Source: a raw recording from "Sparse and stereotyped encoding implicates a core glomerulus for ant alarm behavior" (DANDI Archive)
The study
The authors image odour-evoked calcium signals in the antennal lobe, the first smell centre of the brain, of living transgenic ants given alarm pheromones, general odorants or paraffin oil (control). They ask how alarm pheromones are represented across glomeruli and how alike this is between individuals.

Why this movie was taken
It is one of many recordings across ants and odours, not chosen for what it shows, so it may be uneventful. A worker aged 92-99 days received the alarm pheromone 4-methyl-3-heptanol (12%) from 2.3 to 7.3 s; the same ant has another recording with this odour and one with paraffin oil. Olfactory sensory neuron axons express GCaMP6s (brighter when calcium rises). Right antennal lobe; up is lateral, right anterior, but the picture may be rotated or mirrored. Left panel: fluorescence, dim planes brightened. Right panel: largest dF/F among planes against the first two volumes, black 0% or less, white +150%; falls are not shown, and movement or depth drift can cause speckle, patches or bright edges. Maximum projection of 8 of 33 planes (35-140 µm deep, 15 µm apart), so depths overlap. Sideways movement corrected, bleaching not. 40 volumes, about 1.2 s apart, 0-47.18 s; 0.385 µm per pixel.

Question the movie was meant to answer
Does fluorescence in the antennal lobe change around the odour pulse, and if so where, when and for how long?

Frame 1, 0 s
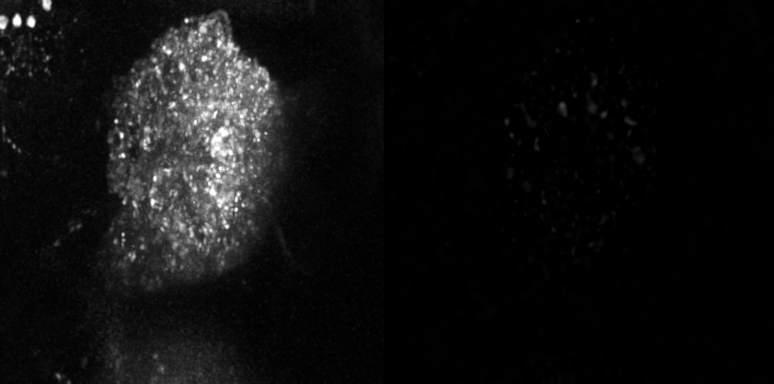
The sensory axons in this antennal lobe are at rest, with the odour still 2.3 s away. Olfactory sensory neurons in the antenna send these axons into the brain, where, as known from other insects, those sharing a receptor generally converge on one glomerulus, a small ball of synapses. There they excite projection neurons, which carry the signal to higher centres, while local interneurons adjust it. Clonal raider ants have roughly 500 glomeruli, so an odour can be encoded by which ones become active.

When 4-methyl-3-heptanol binds its receptors, the neurons should fire, calcium should enter their terminals and GCaMP6s should brighten. Because only sensory axons carry the sensor, the movie reports the lobe's input, not its output.

The lobe is filled with bright puncta, probably axon terminals and small bundles, with few clear glomerular borders because depths overlap. One rounded cluster toward the presumed anterior side is brighter, which may mean dense axons, more sensor or higher resting calcium; brightness alone cannot tell. The dF/F map is almost empty, as expected for a volume that is part of its own baseline, and its scattered specks are more likely slight shifts or noise than firing.

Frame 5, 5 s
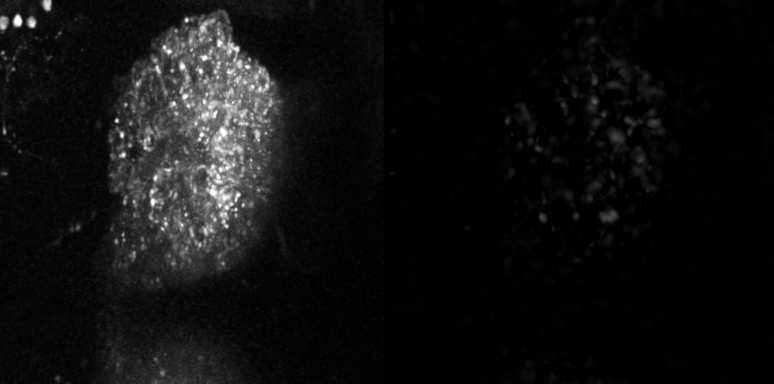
The sensory axons show no clear calcium response midway through the pulse, and the lobe has probably moved instead. From the volume at about 2.4 s, around odour onset, dF/F rises faintly in scattered patches, mostly in the presumed anterior half of the lobe. Two compact patches there, one near mid-lobe and one more medial, stay in place through 5 s, as terminals in activated glomeruli might, but neither appears during the pulse in this ant's other recording with the same odour.

Tissue movement explains these changes better. In the same volume the fine texture of axons changes, short fibres appear in the lateral lobe, and a beaded process outside the lobe changes its appearance, so the brain has probably shifted in depth. The bright rounded cluster also begins to fade as its neighbours sharpen. Lower calcium could dim it, but displacement is likelier. A similar scattered burst occurs at the same moment in this ant's paraffin oil recording, so switching the airflow, rather than smelling the pheromone, may have made the tissue move; that is a guess. A real response should appear in the same compact places in repeat trials and follow its own rise and recovery, while displaced tissue may stay changed.

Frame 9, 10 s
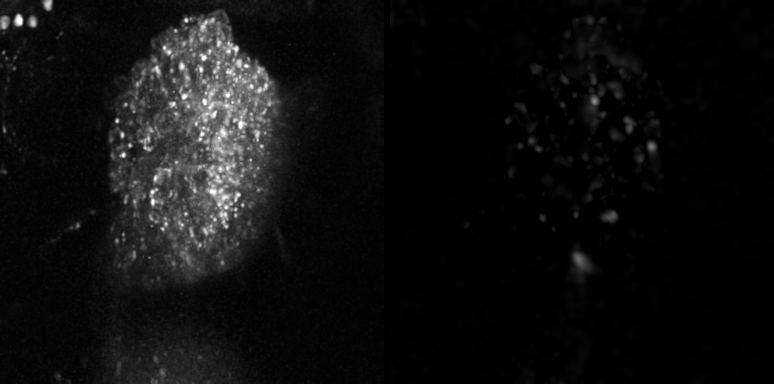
Two small groups of sensory axons probably raise their calcium as the pulse ends, and both do so in the same places in this ant's other recording with this odour. The first is a smooth, wedge-shaped patch at the medial edge of the lobe: barely detectable at 7 s, distinct at 8 s and reaching about 60% above baseline at 10 s. The second is a compact spot near the anterior margin, faint at 7 s, clear at 8 s and still climbing at 10 s. Neither has a clear counterpart at these times in this ant's paraffin oil recording, although the lobe sits differently there. Meanwhile many of the fainter anterior patches fade, including the compact mid-lobe one, whereas the more medial patch changes little.

Repeated growth in the same two compact places fits odour-driven input to a few terminals much better than a lobe-wide shift. The wedge, roughly 50 µm² in projection, could be part of a glomerulus; the anterior spot is smaller and may be a single swelling or terminal cluster. Their lag of about 5-6 s after nominal onset is similar in both trials, so late odour arrival probably contributes, though sensor kinetics or firing after offset may add to it.

A spot in the lateral half, rising since about 4 s, is brighter by 7 s and holds. It does not recur at that place in the other trial, so movement or variable input remains open.

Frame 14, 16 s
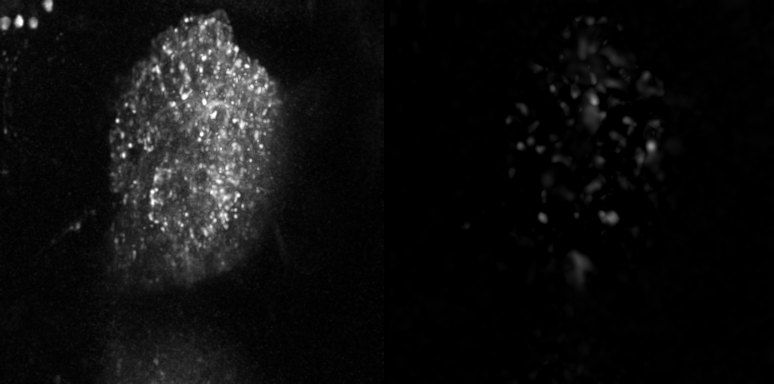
The sensory axons at the medial edge begin to lose calcium while those at the anterior margin reach their highest level. The medial wedge stays near its peak from 10 to 13 s, then falls to about two thirds by 16 s, nearly 9 s after offset. The anterior-margin spot rises smoothly to a peak near 14-15 s and has barely eased by 16 s. Both time courses recur at these sites in this ant's other recording with the odour, so they probably report odour-driven input. The slower spot could receive odour for longer, adapt less or clear calcium more slowly; the movie cannot tell which.

Most other changes look more like tissue displacement. In the lateral half, dF/F broadens from about 13 s, just as a curved fibre sharpens in roughly the same place. New axon structure coming into focus explains that better than continued firing. Small dF/F patches also multiply across the lobe by 15-16 s, with no new stimulus. The more medial patch stays bright without recovery and has no counterpart in the other trial at this time, so it is probably displaced tissue too.

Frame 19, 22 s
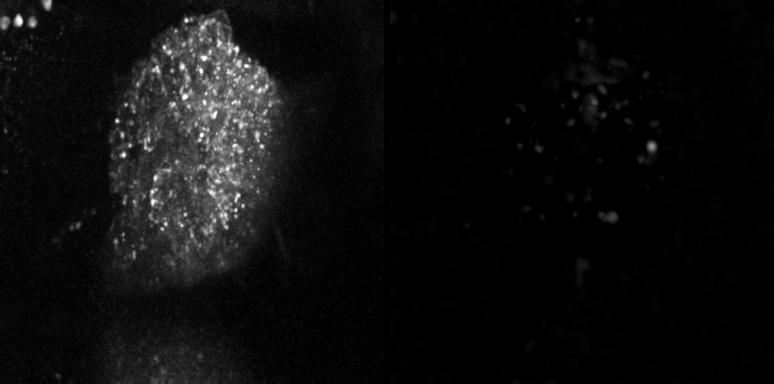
The sensory axons at the medial edge are probably returning toward resting calcium, while those at the anterior margin keep theirs raised. The medial wedge is at a little over half its peak at 17 s, dims gently to 19 s, then weakens by 21 s and is a faint remnant at 22 s. The same decline occurs in this ant's other recording with the odour, which favours calcium clearing over a chance depth shift.

Most other patches are probably tissue movement: they dim at 17 s, brighten together at 18-19 s, then collapse together between 21 and 22 s. So many inputs are unlikely to lose calcium in one step, long after the odour ended. A new faint band in the lateral lobe at 22 s also suggests a changed plane. The displacement looks jerky and partly reversible.

The anterior-margin spot keeps about nine tenths of its peak straight through this collapse. That independence, and its equally long elevation in the other trial, point to sustained calcium in these terminals rather than displacement. The more medial patch instead drops with the others, as moving tissue would.

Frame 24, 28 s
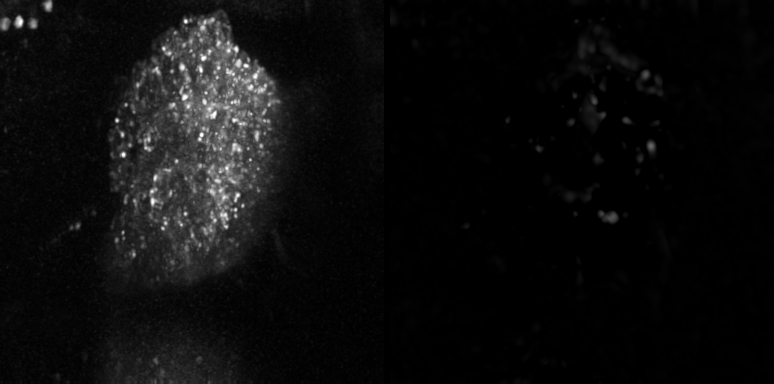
The sensory axons of the medial wedge have nearly returned to baseline, and those at the anterior margin are now losing calcium slowly. The wedge's faint dF/F thins from 23 s and is barely detectable by 28 s, about 20 s after the odour ended. It does not recover when other patches brighten again at 24 and 27 s, so its decline fits calcium clearing from a small set of terminals.

The anterior-margin spot declines steadily from about 80% to 60% of its peak between 23 and 28 s, without following the flicker around it. Such a smooth fall, also present in this ant's other trial, fits gradual recovery from an odour response. Its slower course than the wedge's suggests that the two groups of terminals differ in how long they are driven or how fast they clear calcium.

The rest of the lobe probably continues to move. Scattered patches are numerous at 24 and 27 s but sparser at 25 and 28 s, when an oblique lateral band is clearest, as if the tissue were moving among nearby positions. A ring-like patch emerges near the anterolateral border at 23-24 s and stays. Its late start and outline suggest displaced glomerular edges more than odour input. The more medial patch persists.

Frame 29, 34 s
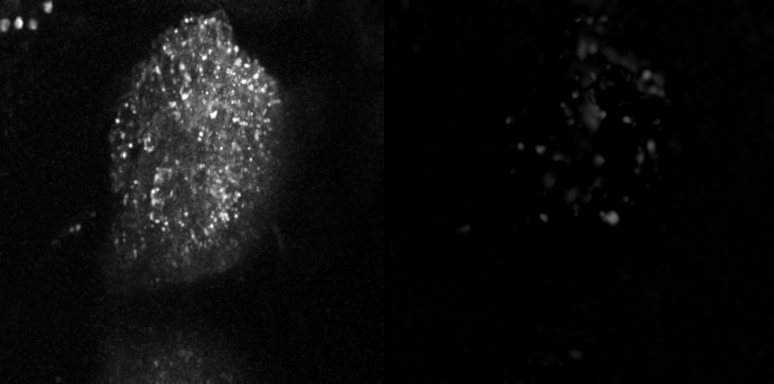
The sensory axons show no new response that can be tied to the odour; the anterior-margin terminals continue to recover, and the other changes are probably mostly tissue movement. Many small dF/F patches return together between 28 and 29 s, stay through 33 s and dim together at 34 s, over 20 s after offset. Unrelated glomeruli are unlikely to switch input on and off in step without a new stimulus.

The medial wedge stays near baseline throughout. The anterior-margin spot falls to about half its peak by 30-34 s even while the patches around it brighten, which again separates its slow calcium decline from the movement. A smooth patch in the lateral half strengthens until 30-33 s and then weakens. It could be spontaneous activity in one glomerulus, but its timing follows the scattered patches closely, so a depth shift is likelier.

The oblique lateral band nearly vanishes at 31 s and is clear again at 33 s while the patches remain strong, so the tissue probably passes through several positions. The anterolateral ring and more medial patch persist, suggesting lasting displacement more than sustained firing.

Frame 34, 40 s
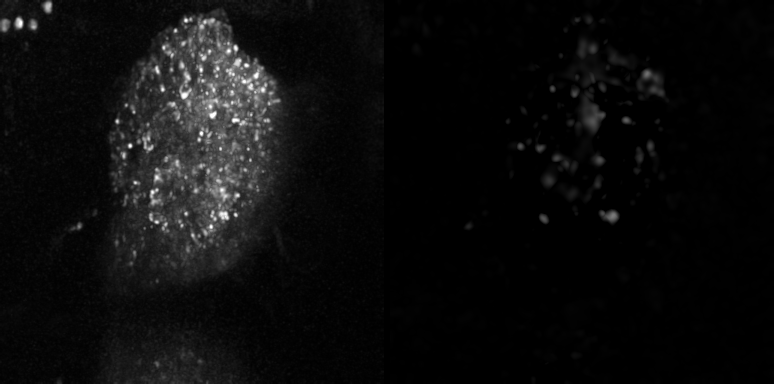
The sensory axons show no new odour response, and the lobe remains in a displaced state that flickers. Most scattered dF/F patches, already weaker at 34 s, are faintest at 35 s, return together by 36 s and then largely hold their positions to 40 s, more than 30 s after offset. Such a shared dip and return without a stimulus fits small depth shifts better than separate glomeruli changing their input.

The smooth patch in the lateral half follows this dip, then stays strong through 40 s. Renewed calcium in one glomerulus remains possible, but the shared timing again favours movement. The anterolateral ring looks fuller and brighter at 40 s, though a single volume cannot establish activity. The more medial patch barely changes, as expected if its axons lie at a lastingly different depth from the baseline.

The two groups of terminals that answered around the pulse behave differently. The medial wedge does not reappear while other patches recover, and the anterior-margin spot sinks further, to about a third of its peak, just as they brighten. Both are therefore unlikely to be products of this movement, and the anterior terminals are still finishing a very slow recovery.

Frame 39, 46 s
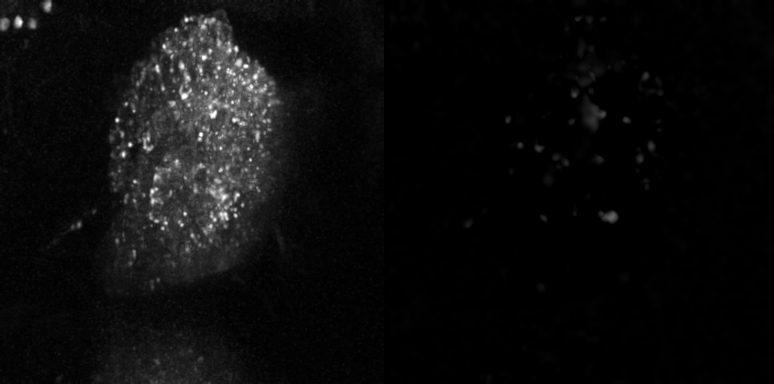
The sensory axons end the recording with no new odour response, and most of the lobe's dF/F probably sinks through another small movement. Scattered patches dim together, mainly between 41 and 42 s, and stay weaker to 46 s. Bleaching may add a slow decline, but it would not produce such a step, and separate glomeruli are unlikely to lose input together without a stimulus.

The anterolateral ring's fullness at 40 s is already fading at 41 s and leaves a thin outline, so it gives no support for sustained firing. The oblique lateral band peaks at 45 s and nearly vanishes by 46 s, again like tissue shifting in depth. The smooth lateral-half patch dims but persists, and the more medial patch stays brightest, nearly 40 s after offset, as lasting displacement would predict.

The anterior-margin spot takes no part in this step: it stays at about a third of its peak to 45 s and is slightly lower at 46 s, so its terminals probably still carry a little extra calcium. The medial wedge does not return. Both rose near the end of the pulse and both did so again in this ant's other recording with the odour, while its paraffin oil recording has no clear counterpart, so an odour-driven input to these two places is the best reading.

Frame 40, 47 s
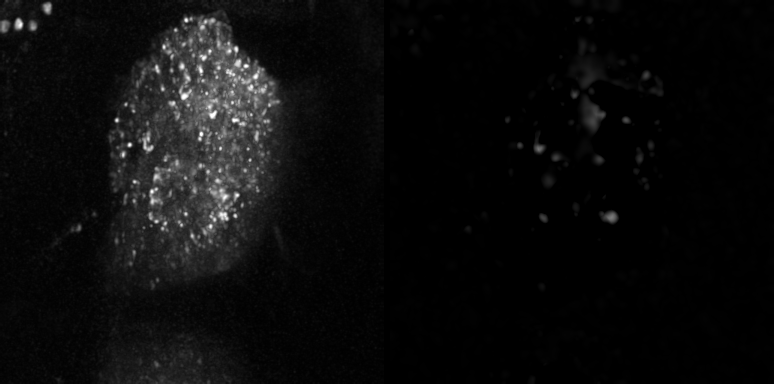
The sensory axons show no new odour response in this last volume, and its small changes fit one more slight movement of the lobe. The smooth lateral-half patch and the diffuse area lateral to it strengthen a little. A thin oblique edge reappears between that area and the anterolateral ring, probably the same band that had nearly vanished at 46 s. One spot in the posterior half gains a short tail, as a fibre coming into focus would. Such thin outlines suggest a changed plane more than calcium entering terminals. These shifts are no larger than the earlier flicker.

The more medial patch stays bright 40 s after offset, and the medial wedge is still absent. The anterior-margin spot is down to less than a fifth of its peak, so those terminals have almost recovered. This recording therefore leaves two small input responses, a faster one at the medial edge and a very slow one at the anterior margin, with no clear sign of lobe-wide activation by 4-methyl-3-heptanol. Movement could still hide weak responses elsewhere.

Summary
Olfactory sensory neurons carry odour signals from the antenna to glomeruli, where their terminals excite projection neurons. GCaMP6s in these axons reports calcium in the lobe's input, not its output. The lobe starts at rest at 0 s. From 2.4 s, scattered faint changes appear with tissue movement; a similar burst occurs in this ant's paraffin oil recording, so it does not require the pheromone. Two compact groups of terminals then brighten. A wedge at the medial edge is barely detectable at 7 s, distinct at 8 s, strongest from 10 to 13 s at about 60% above baseline, and nearly gone by 28 s. A spot at the anterior margin is faint at 7 s, peaks near 14-15 s at about 90%, and declines smoothly to less than a fifth of its peak by 47 s. Both recur in the same places with similar timing in this ant's other recording with the odour. They probably reflect odour-driven calcium entering and slowly leaving a few terminals.

Elsewhere, scattered patches brighten and dim together, for example at 18-19 s, 21-22 s, 34-36 s and 41-42 s, without a new stimulus. Fibres and edges sharpen or vanish alongside some of these changes. Small depth shifts explain this better than synchronized input to unrelated glomeruli. Some patches persist to 47 s, probably because the tissue stays displaced from its baseline position.

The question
Yes: fluorescence changes around the pulse in at least two small places. The medial wedge begins at about 8 s, falls to half its peak at 18-19 s and is near baseline by 28 s. The anterior-margin spot begins at 7-8 s, peaks near 14-15 s, is at about half by 30-34 s and almost recovered at 47 s. Both outlast the pulse. They do not follow the shared flicker of other patches, they repeat in a second trial, and they have no clear counterpart in the paraffin oil recording at these times, though the lobe sits differently there. The frames at 0, 10, 28 and 47 s show their absence, rise and separate recoveries. The more medial patch, anterolateral ring and smooth lateral-half patch cannot be tied to the odour. There is no clear lobe-wide activation, which agrees with sparse responses to alarm pheromones in this species (PMC11265976), but movement could hide weak ones.

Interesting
1. The two responses last very differently after one pulse. The anterior terminals might receive longer drive, adapt less or clear calcium more slowly. I am confident that the difference is real in this ant, as it repeats, but not in its cause. Shorter and longer pulses with a measured odour time course would test this. The lag of about 5-6 s after nominal onset, similar in both trials, probably includes late odour arrival.

2. A small spot in the lateral half rises from about 4 s, peaks at 11-12 s and declines over the next 25 s, much like a response. It does not recur at that place in the other trial, where a different lateral spot about 12 µm away brightens from 6 s. Variable input or depth shifts could explain this; confidence is low. More trials with single-plane traces would separate them.

3. The bright rounded cluster on the presumed anterior side starts to fade by 2.4 s and has not recovered by 47 s. Lost resting calcium is possible, but it also fades in the other trial, starting before the odour, so displacement, bleaching or both are likelier. Three-dimensional registration and a calcium-insensitive marker would tell them apart.

